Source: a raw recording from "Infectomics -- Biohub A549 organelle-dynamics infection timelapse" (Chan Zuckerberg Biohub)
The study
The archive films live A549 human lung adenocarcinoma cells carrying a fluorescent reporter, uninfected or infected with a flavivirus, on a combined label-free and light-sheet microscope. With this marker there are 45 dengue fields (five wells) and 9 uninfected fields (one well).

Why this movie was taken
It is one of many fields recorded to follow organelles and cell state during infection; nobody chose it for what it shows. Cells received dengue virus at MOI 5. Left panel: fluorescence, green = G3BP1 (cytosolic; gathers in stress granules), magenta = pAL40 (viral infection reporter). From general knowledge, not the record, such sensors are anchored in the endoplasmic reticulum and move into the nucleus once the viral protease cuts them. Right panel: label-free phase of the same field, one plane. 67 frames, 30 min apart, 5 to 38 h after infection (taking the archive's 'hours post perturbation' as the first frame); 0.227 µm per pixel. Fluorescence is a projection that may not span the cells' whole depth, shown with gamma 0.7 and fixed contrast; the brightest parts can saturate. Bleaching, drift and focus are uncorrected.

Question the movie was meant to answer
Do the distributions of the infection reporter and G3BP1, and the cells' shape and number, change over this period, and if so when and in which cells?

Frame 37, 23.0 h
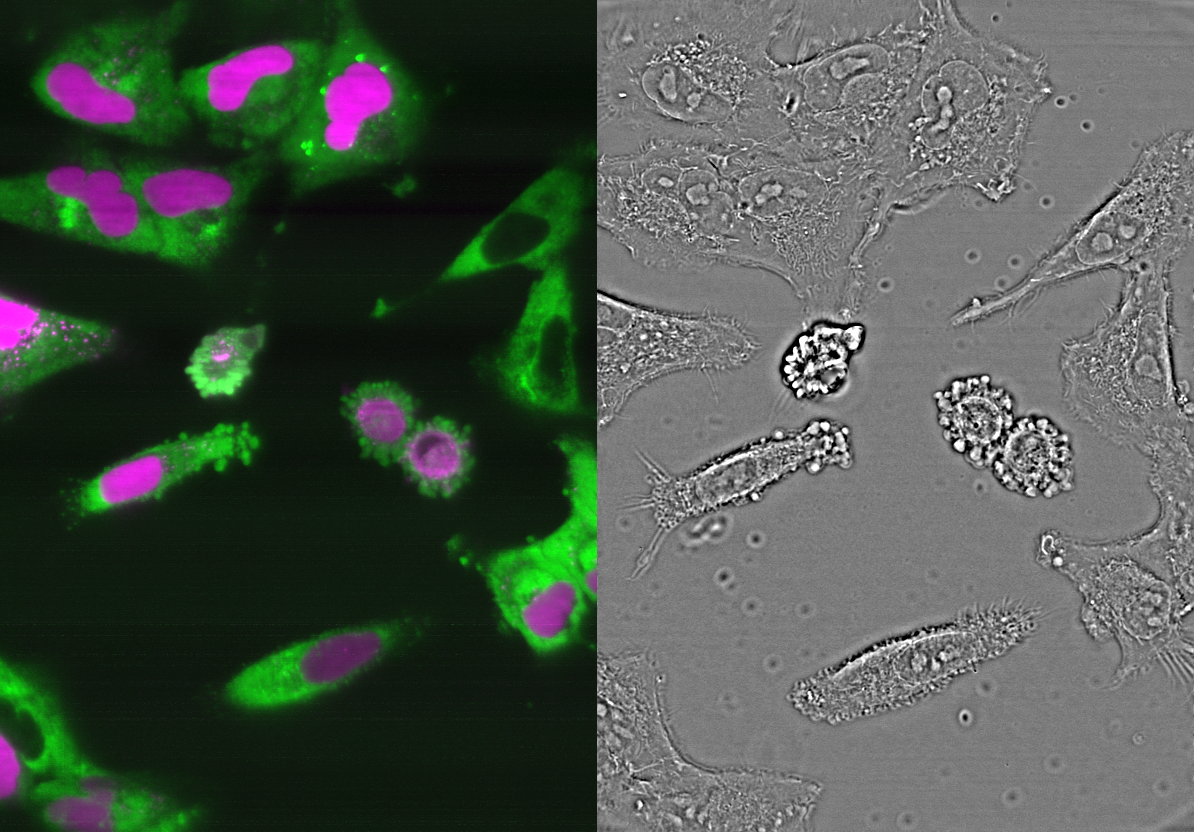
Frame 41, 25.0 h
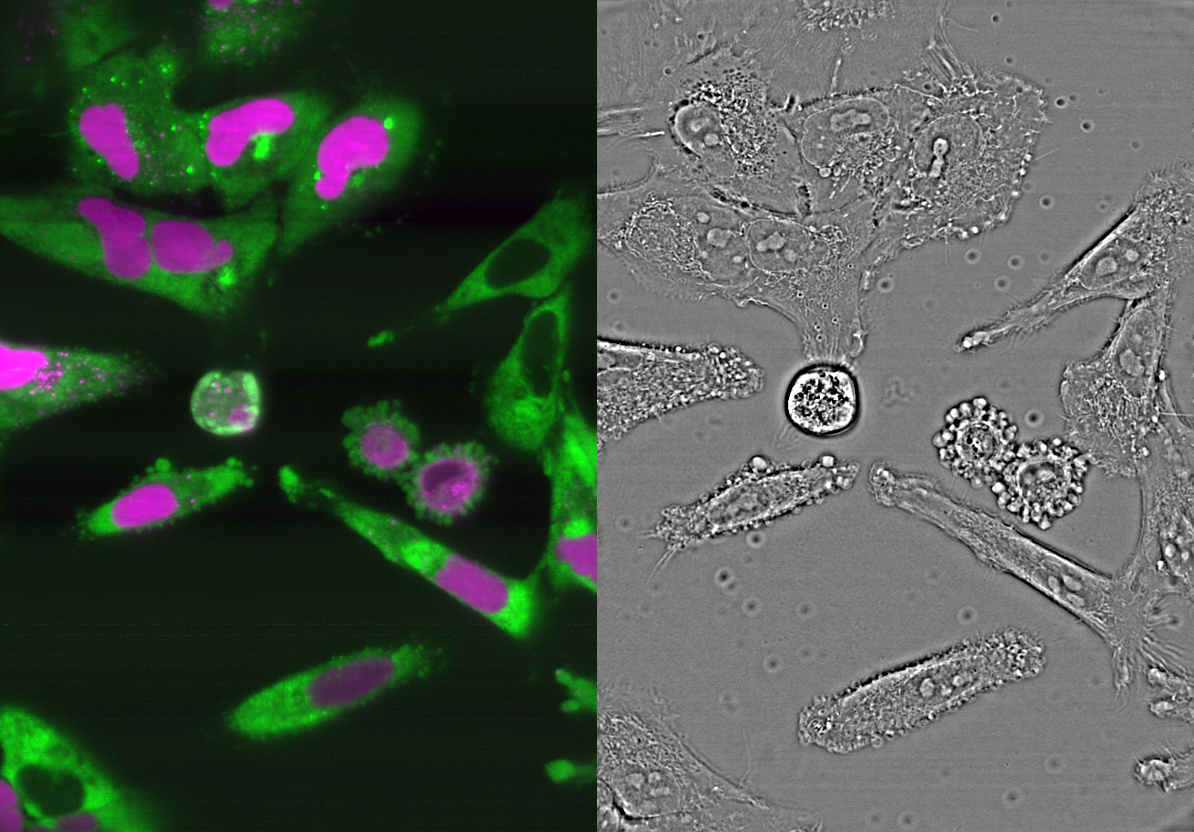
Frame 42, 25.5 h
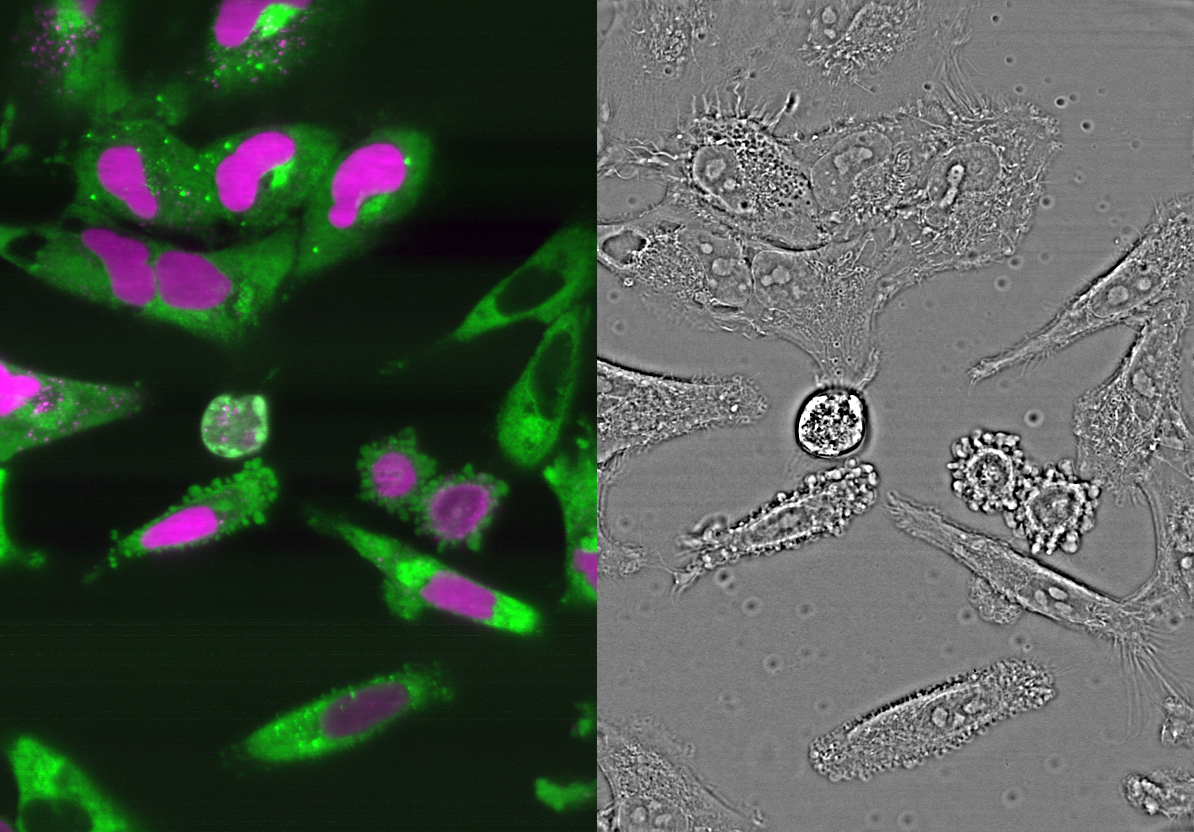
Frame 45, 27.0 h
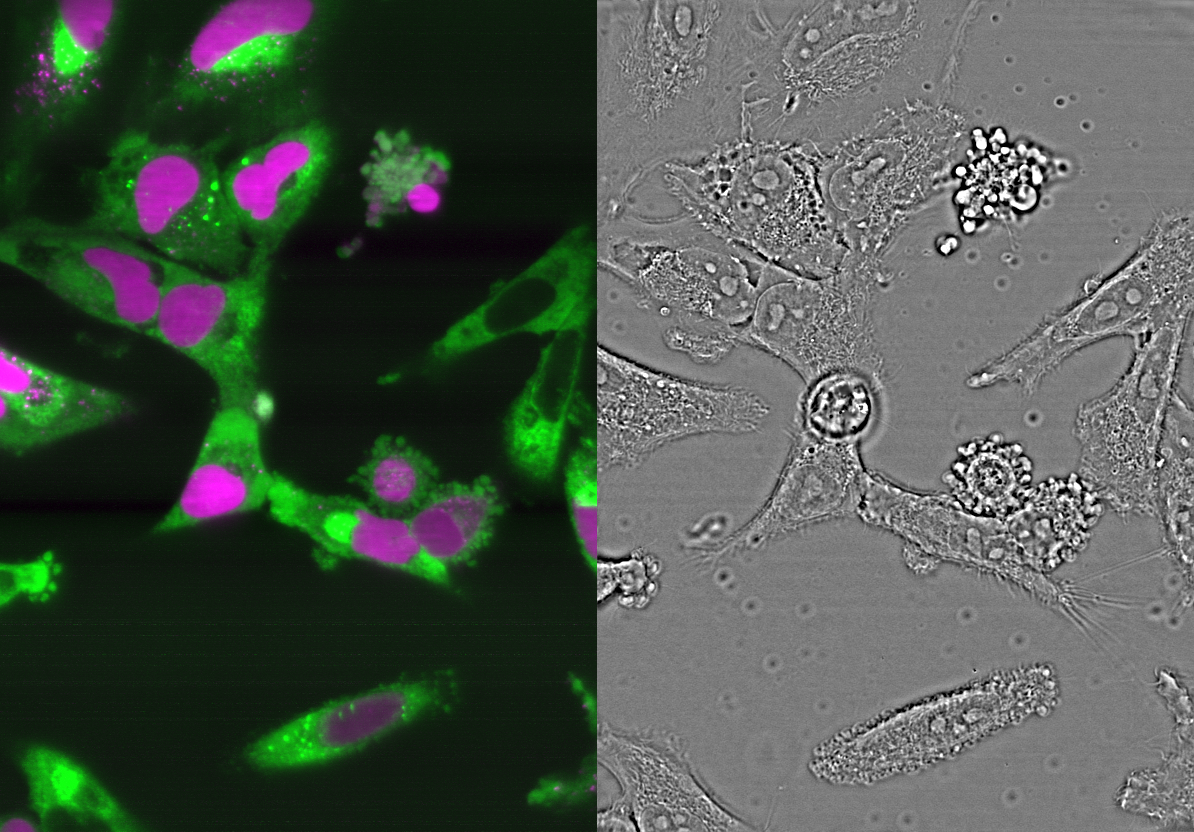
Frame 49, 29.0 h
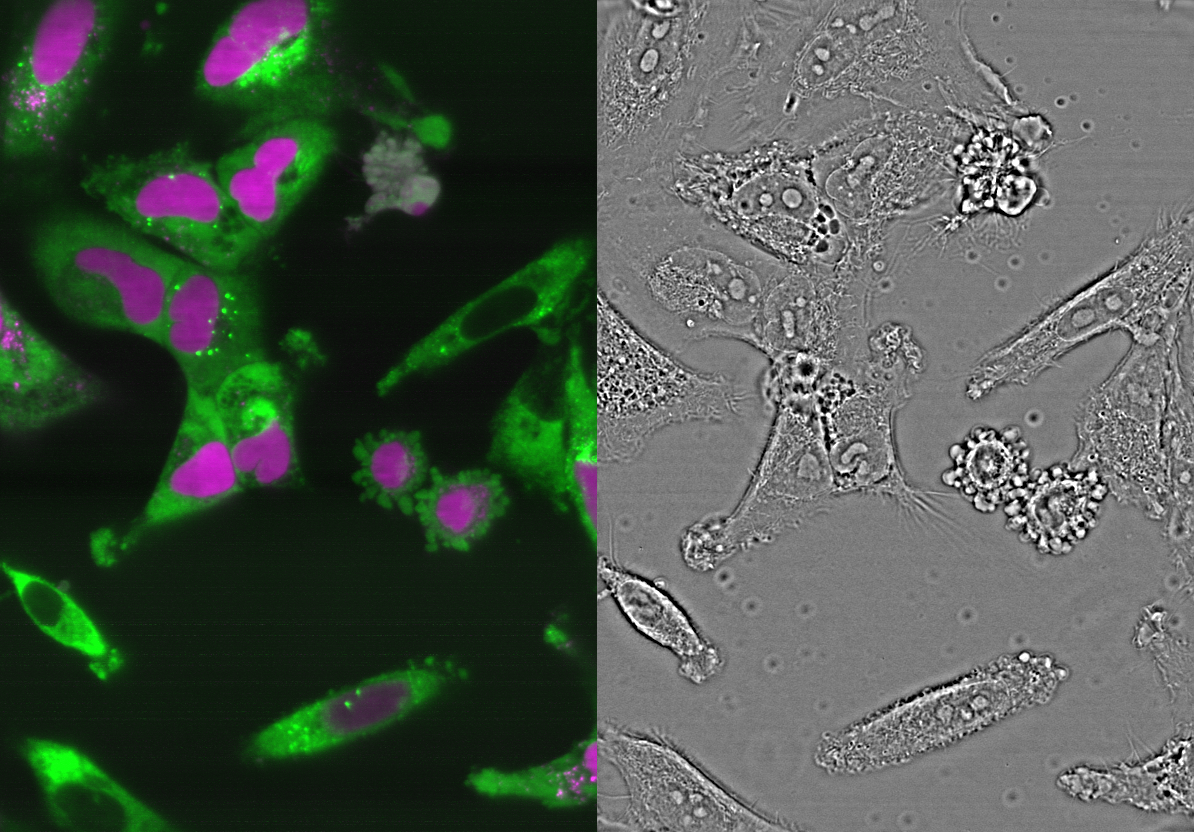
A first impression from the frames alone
A large G3BP1 mass becomes a hollow ring, refills, then breaks up in a living cell. Seen: a patch beside the nucleus since 23 h compacts by 26 h, shows a dark core at 30.5-33 h, is filled at 34 h and breaks up by 35 h, when small bodies appear in the same cytoplasm. Inference: its size, single copy and hollow core are unlike ordinary stress granules. It could be a condensate wrapped around a vacuole or viral membrane, a multiphase shell, or an aggresome-like store that releases G3BP1 into granules.

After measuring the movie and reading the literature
Stress protein store beside nucleus suddenly empties
In dengue-exposed cells a stress-granule protein can gather for hours in one large body beside the nucleus, and in two of seven such cells followed closely that body was lost from view within 30 to 60 minutes, with small granules seen in the same cytoplasm afterwards.

What is missing comes first: there is no viral, membrane or second cytosolic marker, so neither the identity of the body nor transfer of its protein into granules can be tested here.

Dengue remodels the endoplasmic reticulum beside the nucleus and interferes with stress granules, whose scaffold is G3BP1. In this movie one cell, with reporter in its nucleus, holds a single G3BP1 body against the nucleus. It is followed in every frame from 25 to 34.5 h, starts as a diffuse patch near 23 h, covers about 45-65 um2 when well separated, and averages about three times the cytoplasm, a lower bound because of saturation. A dark core is measurable at 31-33.5 h, but the core is intermittent from 28 h, so the reported single hollowing and refilling is too tidy. Between 34.5 and 35.0 h the body is lost, leaving faint speckles in a G3BP1-poor, phase-textured disc, while neighbours stay in focus. Granules are visible afterwards, but their measured excess is no higher than in one earlier blebbing frame.

Large bodies recur: four of four infected movies viewed, from four wells, and neither of two uninfected movies from one well. Sudden, complete loss with later granules is rarer: two of seven mass cells followed. The second, in well B2, repeats the sequence with a clear measured granule rise, but its nucleus lacks the infection signal. Another B2 cell breaks up only partly, a third shows a faint ring lost by eye only, and none of three B1 cells does it. By eye, granules vanish while a body persists or grows in one B2 and one B1 cell. Bodies and granules can also coexist, and one B2 cell makes granules without a large body.

The best reading is that G3BP1 collects in or around a virus-induced membrane centre and in some cells disperses as granules form. Place and size match the main replication compartment reported for ZIKV and DENV and aggresome-like clusters in A549; G3BP1 has been placed at ZIKV replication sites, and G3BP1-dependent RNA condensation tied to disrupted replication organelles. What is left as new is the time course in single living cells.

The projection may not span the cell. It could exaggerate the body through thickness, or lose it if it moved out of depth; the roughly 20% fall in summed signal at the loss fits that or dispersal beyond the measured circle. The remnant left in place argues against simple displacement but does not exclude it. The record has no paper.

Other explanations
1. Thick or folded cytoplasm around a vacuole (first reader's refuter), or movement of the mass out of the projected depth, about 0.2. For: one projection, no second cytosolic marker, vacuoles in both clearest cells, and a roughly 20% fall in summed signal at the loss. Against: about 3x mean enrichment with a sharp border, a G3BP1-poor zone just outside, a remnant left in the same disc, no such body in the uninfected movies. 
2. A giant or multiphase stress granule independent of viral membrane, about 0.15. For: G3BP1 is the scaffold (established). Against: tens of um2, single, juxtanuclear, persists up to 12 h. 
3. Aggresome-like MTOC store without viral RNA, about 0.2; not separable here from the favoured account, since WNV and ZIKV replication membranes themselves gather in aggresome-like structures in A549. 
4. Engulfed corpse: a dying cell touches the cluster at 26-28 h. Less than 0.05; the mass predates contact by about 3 h. 
5. Whole-field focus, bleaching or a well-wide disturbance: less than 0.05. In B2, losses in one field come at frames 51 and 62, though the second coincides within 30 min with the main cell's loss at frame 61 in another well.

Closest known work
NEAREST for the body: PMC10754076 (passages opened): live imaging shows flaviviruses gather ER into perinuclear main replication compartments of 50-300 um2, DENV too (its Figure S2). Same place and size range; it images ER, and no G3BP passage was returned. 
NEAREST for the exchange: PMC10830107 (passages opened): G3BP1-dependent condensation of WNV, ZIKV and SARS-CoV-2 RNA correlates with disrupted replication organelles; with SARS-CoV-2, blocking translation moves genome, N and dsRNA from the organelle to small G3BP1 condensates. But G3BP1 is excluded from the SARS-CoV-2 organelle, and dengue is not listed in its abstract. 
PMC13288479 (passages opened): WNV and ZIKV membranes form aggresome-like, vimentin-caged clusters in A549; G3BP1 granules in about 30% of WNV-infected cells at 24 h. Fixed cells, not dengue. 
PMC6613768 (passages opened): in ZIKV-infected Huh7, G3BP1 strongly colocalises with dsRNA and co-fractionates with replication complexes. Fixed, another virus. 
PMC12282152 (passages opened): arterivirus recruits G3BP1 to the dsRNA region, without true stress granules. Different virus. 
PMC13387004 (passages opened): HCV, G3BP1 lipid-droplet rings while cells can still make stress granules. Different structure. 
PMC5225315 (passages opened): DENV suppresses stress granules; no juxtanuclear mass in passages read. 
PMC4081823 (abstract only): G3BP1 targeted by dengue non-coding RNA. 
LEFT AS NEW: only the hours-long build-up and sudden loss of a juxtanuclear G3BP1 body in single living dengue-exposed cells, with granules following.

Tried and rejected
A field-wide count of small spots did not separate the event from background: it also counts blebs and shows no jump at frame 61 (106, 108, 117 at frames 60-62). The first within-cell spot count missed granules visible by eye in the main cell, so its low values are not used. A median-subtracted version rises clearly only in B2; in the main cell its post-loss value (5.7) equals an earlier blebbing frame (5.6), and its spot numbers do not rise in either cell (main 19 to 22 to 24; B2 19 to 17 to 21). Cytoplasmic rise on release was considered (0.18 to 0.29 main, 0.14 to 0.23 B2), but a check, with another region, gives 0.31 before the loss in the main cell and B2 is back at 0.15 by frame 54; with summed signal falling about 20% in both cells, conservation is not claimed. The third B2 ring is too faint for the area measure. A trigger common to wells at 35 h cannot explain B2's loss at 30 h, but two of the events do fall within 30 min of each other in different wells.

